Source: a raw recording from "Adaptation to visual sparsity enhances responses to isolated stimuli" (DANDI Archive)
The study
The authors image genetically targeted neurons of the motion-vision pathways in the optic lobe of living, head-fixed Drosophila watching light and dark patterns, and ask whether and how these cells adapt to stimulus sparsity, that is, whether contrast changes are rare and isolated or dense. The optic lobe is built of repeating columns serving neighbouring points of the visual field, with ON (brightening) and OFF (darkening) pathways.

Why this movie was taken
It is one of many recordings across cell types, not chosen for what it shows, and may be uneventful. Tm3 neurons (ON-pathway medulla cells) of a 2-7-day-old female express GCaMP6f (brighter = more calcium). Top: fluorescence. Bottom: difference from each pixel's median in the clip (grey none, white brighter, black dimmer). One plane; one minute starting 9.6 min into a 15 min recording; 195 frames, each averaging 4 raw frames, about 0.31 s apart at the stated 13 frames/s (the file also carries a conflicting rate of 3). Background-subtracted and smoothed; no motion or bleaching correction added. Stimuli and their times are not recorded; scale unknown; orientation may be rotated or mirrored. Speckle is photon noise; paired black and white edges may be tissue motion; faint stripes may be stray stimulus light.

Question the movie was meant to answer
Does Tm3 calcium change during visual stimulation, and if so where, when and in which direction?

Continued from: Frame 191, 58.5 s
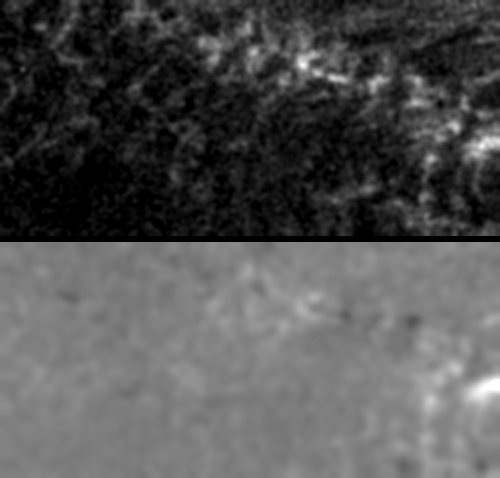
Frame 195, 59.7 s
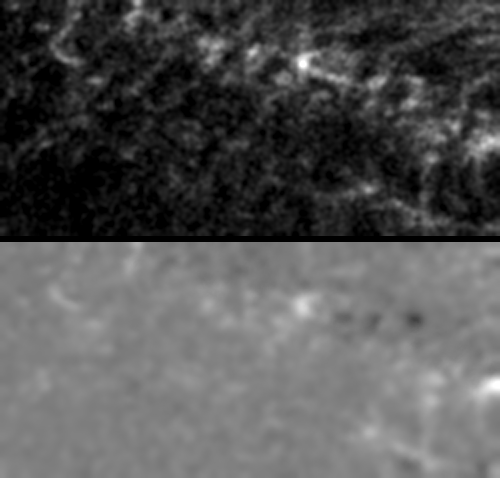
Tm3 columns end the minute with small, mixed responses rather than another shared surge. At 58.8 s the hook side of the centre, the far half and the far end rise modestly with a detached process, then mostly clear by 59.1 s, as a brief, weak ON drive would produce. From 59.4 s a single central bouton loads and stays raised, while boutons in the adjoining far half, especially the upper one, are below median. By 59.7 s the hooked arbor and the detached process are weakly elevated.

The central rise fits local ON drive. The low boutons beside it are no deeper than when the whole layer was quiet at 12 to 15 and 34 to 39 s, and the upper one has been low in most frames since 53.5 s, so a return to the calcium floor explains them without any inhibition from the neighbouring column; slip could contribute along this thin row.

The extreme far-end arbor weakens at 59.1 s, strengthens at 59.4 s, then narrows again. That partial recovery makes slow clearance of a larger load, which I offered at 58.5 s, less sufficient; repeated drive or displacement is likelier. Tm3 calcium therefore changes repeatedly and locally, mainly as brief rises, but adaptation to sparsity cannot be judged without stimulus times.

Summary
Tm3 neurons relay brightening through the medulla to the lobula. From other work, light decrements excite L1, which releases glutamate; brightening reverses this, and Tm3 depolarises and excites T4. Glutamate-gated chloride channels are needed, but not only on Tm3 itself, and GABA receptors contribute (PMC6845231).

Tm3 arbors here showed repeated brief calcium rises from a low floor. At 2.2–4.0 s activity passed between neighbouring columns. Outlying hooked arbors led at 16.0 and 20.0 s, and central and far-end arbors fired separately at 24.0 and 27.4 s. Low activity filled about 7.7–10.2, 12.3–15.4 and 34–39 s, the last broken by a central response at 37.2 s. Broad rises came at 40.0, 45.2, 47.1 and 57.8 s; 47.1 s was the broadest, and most arbors cleared within about 0.6 s. The centre also surged at 51.1 and 53.2 s, and the far end, which often lagged, at 45.2 and 48.9 s. The minute ended with mixed small rises. Discrete arbors changing in place favour calcium. The clearest optical change is at 25.8–28.6 s, when the central boutons changed arrangement and dimmed.

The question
The movie answers partly. Tm3 calcium changes, mainly as brief increases. They appear in selected arbors at 0.9, 2.2–4.0, 16.0, 20.0, 27.4 and 53.2 s, and across much of the layer at 40.0, 45.2, 47.1 and 57.8 s. The fall from 47.1 to 47.7 s shows rapid clearance. No dip is secure evidence of decreased calcium below rest: 26.8 s coincides with the focal change, and those at 33.8, 55.4 and 59.7 s match the level seen whenever the layer is quiet, as expected if activity raises the median. Unknown stimulus times prevent assigning any response to brightening, motion or spontaneous activity. Nothing here shows adaptation to sparsity; later broad peaks cannot be compared without matched stimuli.

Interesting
1. The separate strip joined the band at 11.1, 40.0, 47.1 and 57.5 s, and each stretch followed the part of the band beside it: changes below the centre tracked the core, those nearest the far end tracked the far end (frame-to-frame correlations about 0.75–0.8). One Tm3 population may drive two layers column by column. I am fairly confident that they are co-active, moderately that they belong to the same cells. Sparse labelling with fast two-plane imaging would test this.

2. The far end outlasted the centre at 47.4, 50.2 and 58.2 s. Those columns may receive later or longer input, or clear calcium more slowly. I have low to moderate confidence; 59.4 s favours repeated drive. Identical flashes to each mapped receptive field would separate these.

3. Activity moved in order along the layer several times: toward the centre at 2.2–4.0 s, from centre to hook side at 43.4–44.3 s, and from centre to far end at 53.2–55.4 s. Motion crossing neighbouring receptive fields could do this in either direction, but flashes in sequence would look the same. My confidence in the order is moderate, in motion low. Recorded stimulus times and mapped receptive fields would test it.

